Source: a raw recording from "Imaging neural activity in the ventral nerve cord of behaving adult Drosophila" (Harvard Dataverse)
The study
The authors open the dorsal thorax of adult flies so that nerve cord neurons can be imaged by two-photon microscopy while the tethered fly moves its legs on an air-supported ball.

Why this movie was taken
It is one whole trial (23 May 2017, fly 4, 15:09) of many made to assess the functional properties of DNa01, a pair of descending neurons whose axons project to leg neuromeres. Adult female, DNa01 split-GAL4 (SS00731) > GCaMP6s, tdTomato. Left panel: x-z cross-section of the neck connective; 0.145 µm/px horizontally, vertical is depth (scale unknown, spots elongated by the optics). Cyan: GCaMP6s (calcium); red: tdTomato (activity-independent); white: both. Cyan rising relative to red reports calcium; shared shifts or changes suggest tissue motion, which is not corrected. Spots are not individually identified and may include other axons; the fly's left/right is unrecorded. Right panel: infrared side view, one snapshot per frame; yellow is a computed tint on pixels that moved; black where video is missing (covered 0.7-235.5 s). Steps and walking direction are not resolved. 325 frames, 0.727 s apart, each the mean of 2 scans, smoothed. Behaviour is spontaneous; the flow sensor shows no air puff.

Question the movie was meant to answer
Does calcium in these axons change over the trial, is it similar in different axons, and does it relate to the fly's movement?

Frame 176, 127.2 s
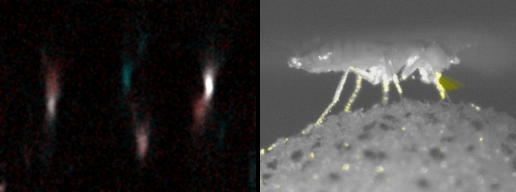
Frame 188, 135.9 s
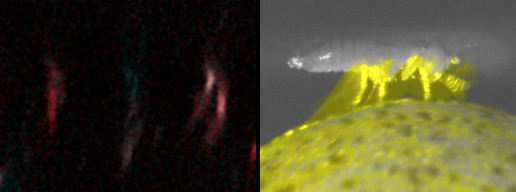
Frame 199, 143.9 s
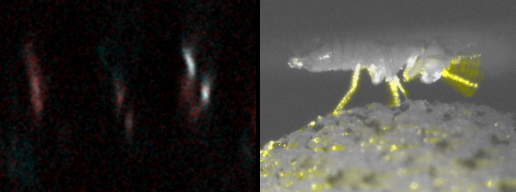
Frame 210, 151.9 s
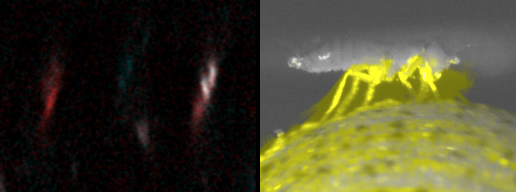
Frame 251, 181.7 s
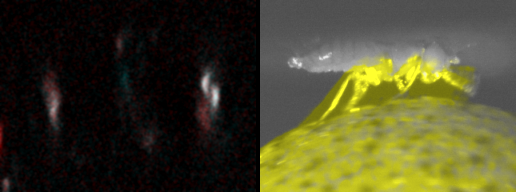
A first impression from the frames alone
The two lateral axons repeatedly tilt in opposite calcium directions for about 3-6 s while the fly keeps moving. Seen: near 119, 163-169, 195-197, 206 and 224-225 s the opposite axon becomes GCaMP6s-rich, or nearly balanced, in its lower part while the neighbour-side axon slips toward tdTomato, then both revert. An earlier full exchange occurs at 18-22 s. The central GCaMP6s-dominated profile stays steady, so a general sensor or focus change is unlikely. Known: left-right DNa01 differences accompany turning in other work. Inference: these are brief reversals of a steering command, produced by opposed inputs or reciprocal inhibition. The pattern is not obligatory, because the opposite axon rises near 229.7 s with no neighbour-side fall.

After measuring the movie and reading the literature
Paired steering neurons see-saw while the fly walks
In this one fly, calcium in one of two matching brain-to-nerve-cord axons rose for a few seconds while the other fell in 9 of 11 cases during continuous movement, as expected from a neuron pair already tied to left and right turns, but two other flies did not show it.

DNa01 is a left-right pair of neurons running from the fly's brain through the neck to the leg centres of the nerve cord. The first reader saw calcium in the two probable DNa01 axons move in opposite directions for seconds while the fly kept moving. In this movie that holds: at all five events named, the left green/red ratio rises 1.5- to 2-fold while the right falls to 0.68-0.82, and both revert. An unbiased search found a right-side fall in 9 of 11 left peaks and a rise in none (p=0.004), and a left-side fall in 5 of 7 right peaks. Changes correlate at -0.51 during movement, in both halves of the trial.

Tissue motion is unlikely: red signals on the two sides change together (+0.75) with no opposed windows. Averaging and smoothing act alike on both axons, and clipping is excluded. Weaker results are a high-pass correlation at p=0.08 and the green signal alone at p=0.06 for window counts. The central profile is not steady, only independent of the axons.

The pattern did not repeat in any of three other movies, from two other flies: their changes correlate at +0.43, +0.04 and +0.05. No other trial of this fly was available. The claim is therefore limited to one trial of one fly.

When this fly stops, both axons fall, and coupling is positive at rest. A shared walking drive plus a left-right turning signal explains this best. Turning itself was not measured: the ball-sensor record is not included. An indirect estimate from motion blur on the ball gave a relation between sideways ball rotation and the left-right calcium difference (about -0.43, null -0.18 to 0.19), but none for yaw, the component the claim predicts, and no consistent relation in the other movies. Opposed inputs and reciprocal inhibition are untested.

The source paper already reports only moderate left-right correlation (0.53) and one-sided events during turns to that side. Calcium imaging and paired recordings tie the DNa01 right-left difference to turning velocity, and the sister pair DNa02 is anti-correlated in turns and suppressed on stopping, with see-saw inputs proposed. What is left is a count of opposed axonal swings in one fly and their absence in two. The effect is probably genuine biology, and expected. The decisive test is this trial's own ball-sensor record.

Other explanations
1) Tissue motion, focus or overlap with a tdTomato-only fibre: about 5%. For: boxes are not registered, profiles split and shift, and the left green centroid lies 5.4 rows below red at high ratio but -0.9 at low. Against: tdTomato moves together on both sides; ratio nearly independent of own tdTomato (0.15, 0.06).
2) Chance alternation of independently active axons: about 5%. For: high-pass p=0.08; 0 of 3 other movies. Against: 9 of 11 peaks, 31 vs 3 windows, both halves of the trial.
3) Asymmetric limb action other than turning: about 10%. For: yaw from blur unrelated, steps not resolved. Against: roll from blur related in this movie.
4) Direct reciprocal inhibition between the axons: not a rival to turning but an untested mechanism; shared opposed inputs fit equally. The lag (0 to 0.7 s) is too coarse with GCaMP6s.
5) Processing: averaging of 2 scans, smoothing, contrast and clipping act alike on both axons and cannot make opposite changes in GCaMP alone with same-sign tdTomato. Clipping (up to 26% of right signal in the worst frame, mean 4.6%) was excluded using unclipped pixels, r=-0.49. The 0.73 s sampling can hide faster exchanges.

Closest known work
Nearest: PMC12279373 (opened). Paired DNa02 recordings are anti-correlated when the fly turns and hyperpolarized when it stops; dual DNa01 recordings (two example pairs in the caption of Figure 3-figure supplement 2) relate rotational velocity to the right-left firing difference; a see-saw model is proposed, worked out for DNa02. Same: cell type, opposed activity, shared drop at stops. Differs: electrophysiology in the brain, not axonal calcium in the neck.
PMC12778575 (opened): DNa01 calcium right-left difference correlates with rotational velocity (10 flies) and precedes it; the passages read do not describe seconds-long exchanges.
PMC6197219 (opened): source, see above.
PMC9605690 (opened): turn-encoding neurons in the connective; cites DNa01 asymmetry.
Left as new: only an explicit count of opposed DNa01 axonal calcium swings in one fly, and its absence in two others; no new principle.

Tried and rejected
High-pass correlation alone (p=0.08, too weak by itself). Lag analysis for a leading side (0 to 0.7 s, not interpretable). Clipping and shared motion as causes. Ball yaw from blur: no relation in the main movie; r=0.23, p<0.01 with the full mask in fly1 1427 but 0.13, p=0.19 with the lower mask. Ball roll from blur: related in the main movie; fly2 1623 and fly1 1427 none; fly1 1432 changes sign with the mask; fly1 1432 yaw with the lower mask -0.23, p=0.02. Several components, masks and lags were tried, uncorrected. Searches 18, 20 and 32 returned mostly unrelated papers; 29 was not followed up.

